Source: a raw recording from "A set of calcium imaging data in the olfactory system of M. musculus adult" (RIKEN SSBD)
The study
The authors use in vivo two-photon GCaMP imaging of sensory neurons, their axon terminals in glomeruli, and mitral/tufted cells, comparing activity during nasal airflow (natural breathing, artificial sniffing or continuous flow) and during odors at several dilutions.

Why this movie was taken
It is one of many odor recordings, not chosen for what it shows, so it may be uneventful. A living, tracheotomized adult mouse receives artificial sniffing (one cycle per 0.6 s, inferred) and 12 s of 'Hex' 1:100 (hexanoic acid or hexanal). Onset near 55 s is inferred, not recorded. GCaMP3 reports calcium in mitral/tufted cells, probably their dendrites in glomeruli. Both panels show the same 453 x 24 µm strip, 0.66 µm per displayed pixel. Top: fluorescence in gray. Bottom: dF/F against the 48-53 s mean (black no change; red +30%, yellow +80%, white +150% or more; blue -25%, cyan -50%), blurred by 4 µm. The 272 frames, each the mean of 3 scans, are 0.103 s apart, from 48.0 to 75.8 s of an 81 s recording. Motion, bleaching and detector offset are uncorrected. Only a thin strip is visible, and no structures are labelled.

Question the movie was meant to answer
Does mitral/tufted calcium signal change around the odor exposure, and if so where, when and in which direction?

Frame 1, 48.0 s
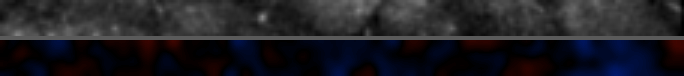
Mitral and tufted cells are the output neurons of the olfactory bulb. Each typically sends one apical dendrite into a glomerulus, where axons of sensory neurons sharing one odorant receptor release glutamate onto its tuft. Periglomerular and short-axon cells inhibit these tufts, so an odor can either raise or lower their calcium, which GCaMP3 reports with a lag of some hundreds of milliseconds. In other work, airflow alone also drives sensory neurons, partly through mechanical sensitivity, so artificial sniffing can keep this circuit rhythmically active before any odor arrives. Hexanoic acid or hexanal will test which tufts depart from that ongoing activity, and in which direction.

At 48.0 s, some 7 s before the inferred onset, the tissue is in its airflow-only state. Diffuse, moderately fluorescent neuropil territories, separated by darker gaps, are probably glomerular tufts; the few small bright spots could be cell bodies or dendrites cut across. Calcium signal lies close to the baseline mean, with weak, scattered rises and dips that noise could explain. The broadest dip covers the bright territory near one end of the strip, perhaps a trough in sniff-coupled activity, although slight motion could produce it too; only its recurrence at the sniff period would tell.

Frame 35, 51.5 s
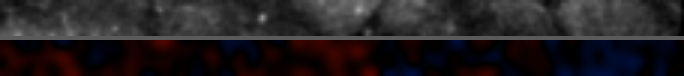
The mitral/tufted network is already following the artificial sniffs, before any odor arrives. In the strip-end territory, calcium signal rises and falls every 0.6 s by about 4% either side of its mean. The large mid-strip territory beside a dark gap does the same, with each peak roughly 0.1 s later; its strongest single rise, about +8% at 51.4 s, is one of these cycles. The territories between them swing by only 1-2%, and the far end hardly at all.

The recurrence at the sniff period identifies the dip at 48.0 s as one trough of this rhythm. In other work, rhythmic airflow without odor locks sensory neurons to the sniff, at least partly through mechanosensation (PMC7378796). Receptor type probably sets how strongly, and how late in the cycle, each glomerulus is driven, although local inhibition could also delay one of them. The tissue hardly shifts with the sniff, so movement is a poor explanation. These small cycles are the background from which an odor response must depart.

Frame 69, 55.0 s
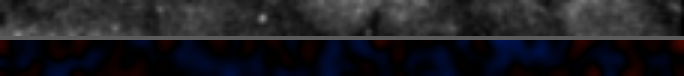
The mitral/tufted network stays locked to the sniffs up to the inferred odor onset, with no sustained change in calcium. The tufts of the strip-end and mid-strip territories still swing by about 4% either side of baseline. Strip-end peaks reach about +6-7%, for example at 51.9 and 54.3 s; mid-strip peaks reach +6-7% at 53.2 and 53.7 s, usually about 0.1 s after the strip-end ones. Both return to -4 to -6% between sniffs. The cycle is uneven from one inhalation to the next, and the last one is weak: near 55.0 s the strip-end territory only regains its baseline and the mid-strip territory stays slightly below it.

A brief input shared by the tufts of one glomerulus at each inhalation fits this rhythm, and the steady delay between the two territories suggests that their receptors or local circuits handle the same airflow differently. The absence of a response at 55.0 s does not show that these cells ignore the odor: delivery, sensory transduction and GCaMP3 all add delay.

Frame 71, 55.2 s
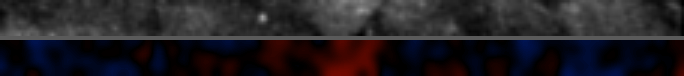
The tufts of the mid-strip glomerulus-like territory have probably begun to be excited, possibly the first odor response. Their calcium is mixed, near or below baseline, at 55.0 and 55.1 s, then rises almost together by 55.2 s, to clearly above baseline but still below +30%. The rise stops near the dark gap, and the neighbouring territory beyond it stays near baseline, as does the bright one near the strip's end. This fits glutamate release from one receptor's axons onto a shared set of tufts; in other work, gap junctions and glutamate spillover help synchronize such sister cells.

The small bright spots hold their positions, which argues against sideways movement but not a focus shift. Weaker signal also extends into dim neuropil on the side away from the gap, perhaps from tuft edges or out-of-focus light. Because one sample carries the rise, and this territory also rose before the odor, only persistence would separate an odor response from airflow-driven or spontaneous input.

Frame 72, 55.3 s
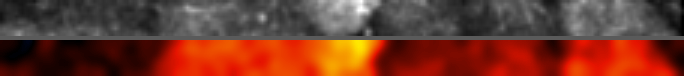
Mitral and tufted tufts in several territories are probably excited almost together, the first strong candidate for an odor response. In about 0.1 s, calcium signal in the mid-strip territory climbs from about +8% to +60% on average, reaching +80% in the part next to the dark gap. The dim neuropil beside it and the bright territory near the strip's end, both around baseline at 55.2 s, pass +30%. The region just beyond the dark gap rises less, to about +15-20%, and the far end only to about +5%. Such unequal, sharply bordered steps fit glomeruli with different receptors receiving different input from one inhalation of odor, so my single-glomerulus reading at 55.2 s was too narrow.

The small bright spot keeps its place and stays as bright as before while the neuropil around it brightens, and thin processes appear because they too gain calcium, so a focus shift is not needed to explain the jump. It is several times larger than any airflow-only peak. A flow change at valve opening could also excite sensory neurons mechanically, and only persistence or an odorless trial would separate the two.

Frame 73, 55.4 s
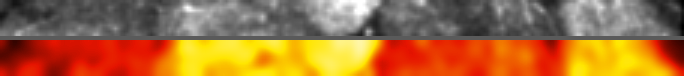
Excitation of the mitral/tufted network is still building and now involves nearly the whole strip, in graded amounts. Calcium signal in the mid-strip tufts averages close to +100%. The neuropil beside them and the territory near the strip's end climb from about +35% to +75-80%. The region beyond the dark gap reaches about +40%, and the far end, near +5% at 55.3 s, about +26%. A climb over several samples fits GCaMP3 integrating a burst of spikes better than a single-sample jump would.

The borders between strong and weak territories stay where they were, as expected if glomeruli receive different amounts of receptor-specific input. The mid-strip tufts lead the others by a little under 0.1 s. The far end looks late mainly because its response is small. Its fairly even rise could reflect weak receptor input, lateral excitation, or out-of-focus light from active tufts. A small spot there brightens in place, which argues against sideways movement. No suppression is visible, but odor-driven and flow-driven excitation remain unseparated.

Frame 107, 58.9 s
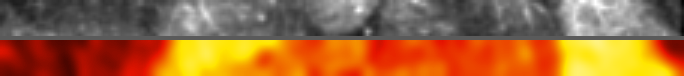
The odor response becomes a train of sniff-locked excitations, and the tufts of different territories adapt at different rates. Mid-strip tufts peak first, near +119% at 55.5 s; the neuropil beside them and the strip-end tufts are strongest on the next sniff, near +135% and +124% at 56.0-56.1 s. Every inhalation then drives a new rise, with falls of 30-50 percentage points between. The mid-strip peaks shrink to about +73% by 58.4 s, whereas those of the neuropil and strip-end tufts remain near +113%. The far end drops from peaks near +48% to below +30%, and the region beyond the gap settles between these extremes.

Odor also shifts timing. If the sniff clock is constant, mid-strip peaks now come about 0.1 s earlier in the cycle than under airflow alone, almost together with the strip-end ones. Stronger receptor drive could bring tufts to threshold sooner. Persistence over several sniffs, within stable borders, favours real activity. The neuropil's larger, longer response corrects my suggestion of tuft edges or out-of-focus light: it probably includes another glomerulus. Receptor adaptation and inhibition by periglomerular cells could cause the unequal decline. No territory falls below baseline, but a lasting flow change is still possible.

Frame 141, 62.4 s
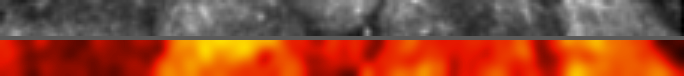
Every sniff still drives the mitral/tufted network, but with less force, so the tufts are adapting while odor is probably still present. From 59 to 62.4 s, sniff peaks in the strip-end territory fall from about +100% to +87%, in the neuropil beside the mid-strip tufts from about +107% to +95%, and in the mid-strip tufts from about +69% to +57%. Between inhalations these territories fall back to about +45%, +55% and +25%, while the far end cycles weakly around +20%. Strip-end peaks now come almost 0.1 s before the mid-strip ones.

Beyond the dark gap, the tufts follow another course: their peaks sink from about +70% at 59.2 s to +37% at 61.0 s, then recover to about +50-55% at 62.2 s while the strip-end peaks keep falling. This argues against one uniform decay from bleaching or focus drift. Receptor adaptation and local inhibition could underlie the general decline. The recovery spans two sniffs, so it is a slow change in drive to these tufts, or in their inhibition, more than the effect of one inhalation. No territory is suppressed below baseline.

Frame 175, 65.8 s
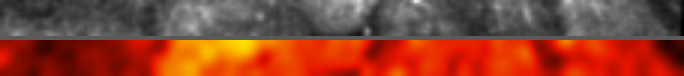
The tufts of different territories now differ in how far they have adapted, while all remain locked to the sniff. In the mid-strip territory adaptation has stopped: six successive sniff peaks hold at about +55-59%, with troughs near +25%. The strip-end tufts keep losing strength, their peaks falling from about +85% to +66%, and those of the neighbouring neuropil slip from about +89% to +78%. Beyond the gap, peaks vary between about +35% and +50% without a trend, and the far end cycles weakly around +15-20%.

The strip-end peaks come earlier and earlier, about 0.11 s before the mid-strip ones, whereas the mid-strip timing within the sniff does not move. A gradual advance in one glomerulus only cannot come from a change in the sniff itself. Falling receptor sensitivity combined with earlier-acting local inhibition could cut each strip-end response short, which would shrink it and move its peak forward; this is a guess. Steady mid-strip peaks mean that this receptor's axons still deliver nearly constant excitation at each inhalation, or that adaptation and inhibition have come into balance. No sustained suppression is visible.

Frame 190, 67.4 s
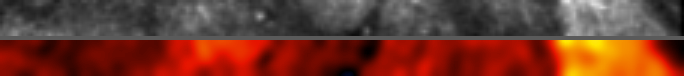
The mitral/tufted network gives its last two full sniff-locked responses and then begins to lose the odor drive. Strip-end tufts peak at 66.1 and 66.7 s, near +63%. The mid-strip tufts (about +51%) and neighbouring neuropil (about +75%) follow about 0.1 s later, and the weaker tufts beyond the gap later still. The territories therefore cycle in sequence. They are not in opposite phase: all are low together near 66.5 s. Different receptor kinetics or local inhibition could set the order, and the same small lag existed under airflow alone.

After 67.0 s the sequence breaks. The strip-end tufts rise again on schedule, from +25% at 67.1 s to about +60% at 67.4 s. The mid-strip tufts should be climbing by then but keep falling, to about +10%, the lowest since the response began, and the neuropil falls below +30%. Missing one inhalation-driven response fits odor offset, inferred near 67 s. The strip-end tufts still receive excitation, or lose an inhibition that had limited them, when their neighbours stop responding.

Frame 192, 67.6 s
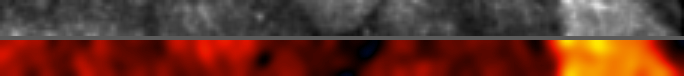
The tufts of the mid-strip territory miss a sniff, while those at the strip's end do not relax between sniffs. Mid-strip calcium signal should peak near 67.5 s, one sniff after 66.9 s; instead it continues down, from about +10% to +5%. The neighbouring neuropil falls from about +29% to +20%, and the region beyond the gap from about +19% to +12%. The far end stays near +10-15%.

The strip-end tufts dip only to about +52% at 67.5 s, where earlier troughs reached about +25%, and are back near +60% by 67.6 s. The excitation there outlasts one inhalation and fills the usual pause. A missed response in most territories fits odor leaving the nose. Unequal offsets could follow if odor clears slowly from sensitive receptors, if release from inhibition prolongs firing at the strip's end, or if the airflow itself changes when the valve closes. The small bright spot keeps its place, and the fall involves several territories at once, so sideways movement does not explain it. No tufts are clearly suppressed.

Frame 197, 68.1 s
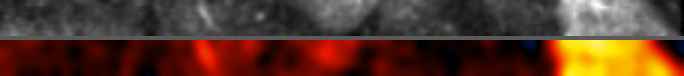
The tufts of different glomeruli diverge after the inferred odor offset: the strip-end territory gains calcium while most others relax. Its average climbs from about +59% at 67.6 s to +87% at 67.9 s, higher than any of its sniff peaks in the last 4 s of odor, then eases to +75% at 68.1 s, so a shallow sniff ripple persists on a raised level. The neuropil beside the mid-strip tufts sinks slowly to about +17%, the far end to about +7% and the region beyond the gap to about +4%. The strip-end tufts thus give an offset response. In other work, mouse bulb glomeruli show such responses, perhaps through release of odor-evoked inhibition, though mostly where the odor had not excited them (PMC13066794). Lingering odor at sensitive receptors is another possibility.

The mid-strip tufts reach their lowest level, about +4%, at 67.7-67.8 s, then rise to about +17% at 68.1 s, within the territory's outline and ending at the gap. This is two sniffs after the 66.9 s peak, so inhalation is driving them again after one missed response.

Within the fading neuropil, a thin process, probably a dendrite, stands out near +35%, keeping its own calcium as its surroundings lose theirs.

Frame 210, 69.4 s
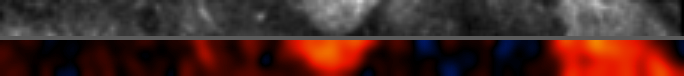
Inhalation excites the mid-strip tufts again after the inferred odor offset, while those at the strip's end peak once more and begin to relax. In the core of the mid-strip territory, calcium signal falls to about +12% at 68.4 s, rises to about +42% at 68.7 s, drops to +17% at 69.0 s and reaches about +50% at 69.3 s. Strip-end tufts peak at +90% at 68.4 s and +68% at 69.0 s, falling to +54% and then +34% between. Both keep the 0.6 s sniff period.

The strip-end peaks now lead the mid-strip ones by about 0.24 s, twice the lead during odor, so the two look almost opposite. Odor had brought them closer in time, and its departure lets them separate. The mid-strip cycle is several times larger than before odor, so lingering odor, or reduced inhibition of airflow-driven input, is possible. Falls as fast as these occurred in all strongly responding territories during odor, so they do not require focus tilt.

The probable dendrite fades gradually by 69.4 s, while the far end and the region beyond the gap return to near baseline.

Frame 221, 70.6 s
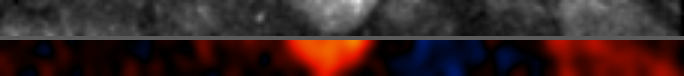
The tufts of the mid-strip and strip-end territories remain sniff-locked, but only the strip-end tufts are winding down. In the mid-strip core, calcium signal returns to about +47-50% near 69.3, 69.9 and 70.5 s and falls to about +17% between. Strip-end peaks come some 0.2 s before each mid-strip peak, at 69.7 and 70.3 s. Their height falls from about +48% to +35%, and the signal ends near +14%. Odor clearing or local inhibition could end the strip-end drive, while inhalation still recruits the mid-strip tufts fully. Movement is a poor explanation for the rhythm: it fills the territory evenly, and its neighbours do not change.

Beyond the dark gap, tufts average slightly below baseline, with small patches near -10% that stay in place and broaden, so dismissing this dip as flicker now looks wrong. Periglomerular inhibition or reduced airflow-driven input could lower them. However, the small bright spot has shifted by about 1 µm since baseline, so some fixed patches reflect displacement and suppression remains tentative. The far end and the responsive neuropil stay within a few percent of baseline.

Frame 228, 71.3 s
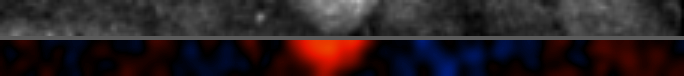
The strip-end tufts have almost finished relaxing after the inferred odor offset, while the mid-strip tufts keep a strong rhythm. Strip-end calcium signal makes one last modest sniff peak, about +20% at 70.9 s, then slides to about +4% by 71.3 s. In the mid-strip core it falls from about +48% to +15% at 70.8-70.9 s, returns to about +48% at 71.1 s and drops again, so its peaks remain one sniff apart and have barely shrunk.

The strip-end peak still leads the mid-strip one by about 0.2 s, so the order between these glomeruli is kept even as one of them fades. The mid-strip cycle stays full size as the strip-end cycle shrinks, which argues that each is driven by its own input and not by a shared movement. Inhalation-driven input to the mid-strip tufts is stronger than before the odor, perhaps through residual odor or altered inhibition.

Beyond the gap, the weak dip, about 3% on average, persists through both phases of the mid-strip cycle, which fits sustained inhibition, reduced input or a lasting small displacement.

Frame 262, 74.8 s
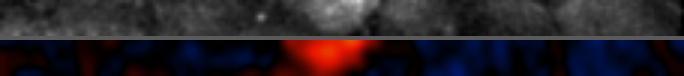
The strip-end tufts finish relaxing, lose their sniff rhythm and settle below their pre-odor calcium level, while the mid-strip tufts stay excited nearly 8 s after the inferred offset. Strip-end sniff peaks shrink from about +17% at 71.5 s to +11% at 72.1 s. The average then turns negative, reaching about -5 to -6% by 74 s, with swings of barely 1%, where airflow alone had driven 4%. This level is close to its pre-odor troughs, as if inhalation no longer excited these tufts. Receptor or synaptic adaptation could cause that; in other work, suppressed mitral/tufted calcium is nearly always accompanied by reduced glutamate input (PMC8059884). Periglomerular inhibition is also possible.

Beyond the gap and in the neuropil, calcium averages 3-4% below baseline, while the far end stays at its own. Bleaching alone would not be expected to spare one region or abolish a rhythm, though it may contribute.

The mid-strip core cycles at every sniff, between about +15% and +40%, slightly less than before 71 s. Continued inhalation-driven input, residual odor or reduced local inhibition could maintain it; the small spot beside it is displaced by only about 1 µm.

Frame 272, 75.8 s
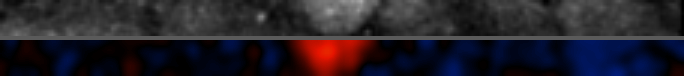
The mid-strip tufts still undergo rhythmic excitation almost 9 s after the inferred odor offset. In the territory's core, calcium signal falls to about +12% at 75.1 s, rises to about +38% at 75.3 s, sinks to about +14% by 75.7 s and climbs again at 75.8 s. The cycle lasts 0.6 s, one sniff, so inhalation is driving it, and lingering odor or reduced inhibition could keep it stronger than under airflow before the odor. The rhythm brightens the whole territory and leaves its neighbours unchanged, so local movement is an unlikely source.

The strip-end tufts average about 7% below baseline and no longer cycle with the sniff. The same airflow therefore still excites one glomerulus strongly and another hardly at all, the reverse of a shared mechanical disturbance. Adaptation of the strip-end input or lasting inhibition could explain it. Weak dips of about 3% beyond the gap and in the neuropil could have the same origin or reflect bleaching, while the far end averages at baseline. Odor-period excitation is much better supported than any inhibition, but the strip-end tufts do seem to have lost their airflow-driven activity.

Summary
Sensory axons sharing one odorant receptor converge on a glomerulus and excite mitral/tufted tufts there, while periglomerular and short-axon cells restrain them. Because each territory receives different receptor input, one odor can produce several calcium time courses.

From 48 to 55 s, under airflow alone, the mid-strip and strip-end tufts cycled with the sniff (0.6 s, about 4% either side of baseline), the strip-end leading by about 0.1 s. At 55.2 s the mid-strip tufts began to rise; by 55.3 s the adjacent neuropil and the strip-end territory had joined, and by 55.4 s nearly the whole strip. Twenty sniff-locked responses followed. Peaks reached +119% mid-strip at 55.5 s and +135% in the neuropil near 56 s, then adapted unequally: the mid-strip fell early and held near +55%, while the strip-end declined throughout.

After 67 s the mid-strip tufts missed one sniff and nearly reached baseline at 67.7 s, and the neuropil, the region beyond the gap and the far end relaxed. Strip-end tufts rose to about +90% at 67.9-68.4 s, relaxed by 71.3 s, then lost their rhythm and settled about 6% below baseline. Mid-strip tufts kept cycling with the sniff, between about +15% and +50% in their core, until the end.

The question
Largely answered. Calcium signal increases throughout most of the strip from 55.2-55.4 s, close to the inferred odor onset, most strongly in the mid-strip tufts, the neuropil beside them and the strip-end territory, and does so at every sniff. The 55.3 s frame shows the unequal onset; 65.8 s shows that excitation persists; 69.4 s shows the different offsets. Three repeat trials of the same odor show the same territories, order and offsets, which excludes chance focus drift.

Downward change is small but probably real at the strip's end. After the odor its signal averages 6-8% below baseline in all four trials, and its sniff rhythm is less than half of its pre-odor size, while the far end stays within 3% of baseline; uniform bleaching would not produce this. Whether the cause is inhibition or weaker sensory input is unknown. Without an odorless control or valve record, odor drive cannot be separated from a flow change at the valve.

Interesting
1. Odor changes the timing of tufts within the sniff. If the sniff clock is constant, mid-strip peaks come about 0.1 s earlier during odor than before it and move back partly afterwards; strip-end peaks keep advancing through the odor. The strip-end lead is about 0.1 s before odor, near zero at first, 0.12 s late in odor and 0.2 s after it. The shift recurs in all four trials, so I am fairly confident of it, but GCaMP3 could distort peak times. Recording the sniff signal and imaging the axon terminals would show whether it starts in sensory neurons.

2. Strip-end tufts gain calcium when the others relax, in every trial. Slow odor clearance, or release from inhibition as proposed for offset responses in the mouse bulb (PMC13066794), could do this; there, offset responses are mostly opposite in sign to the odor response, unlike here. Varying odor duration and locally blocking GABA receptors would help.

3. Mid-strip tufts cycle more strongly after the odor than before it, clearly in three trials and weakly in the fourth, while strip-end cycling almost disappears. Residual odor at one receptor, with adaptation at the other, or altered inhibition could explain it. Blank-air trials and a longer recording would test this.

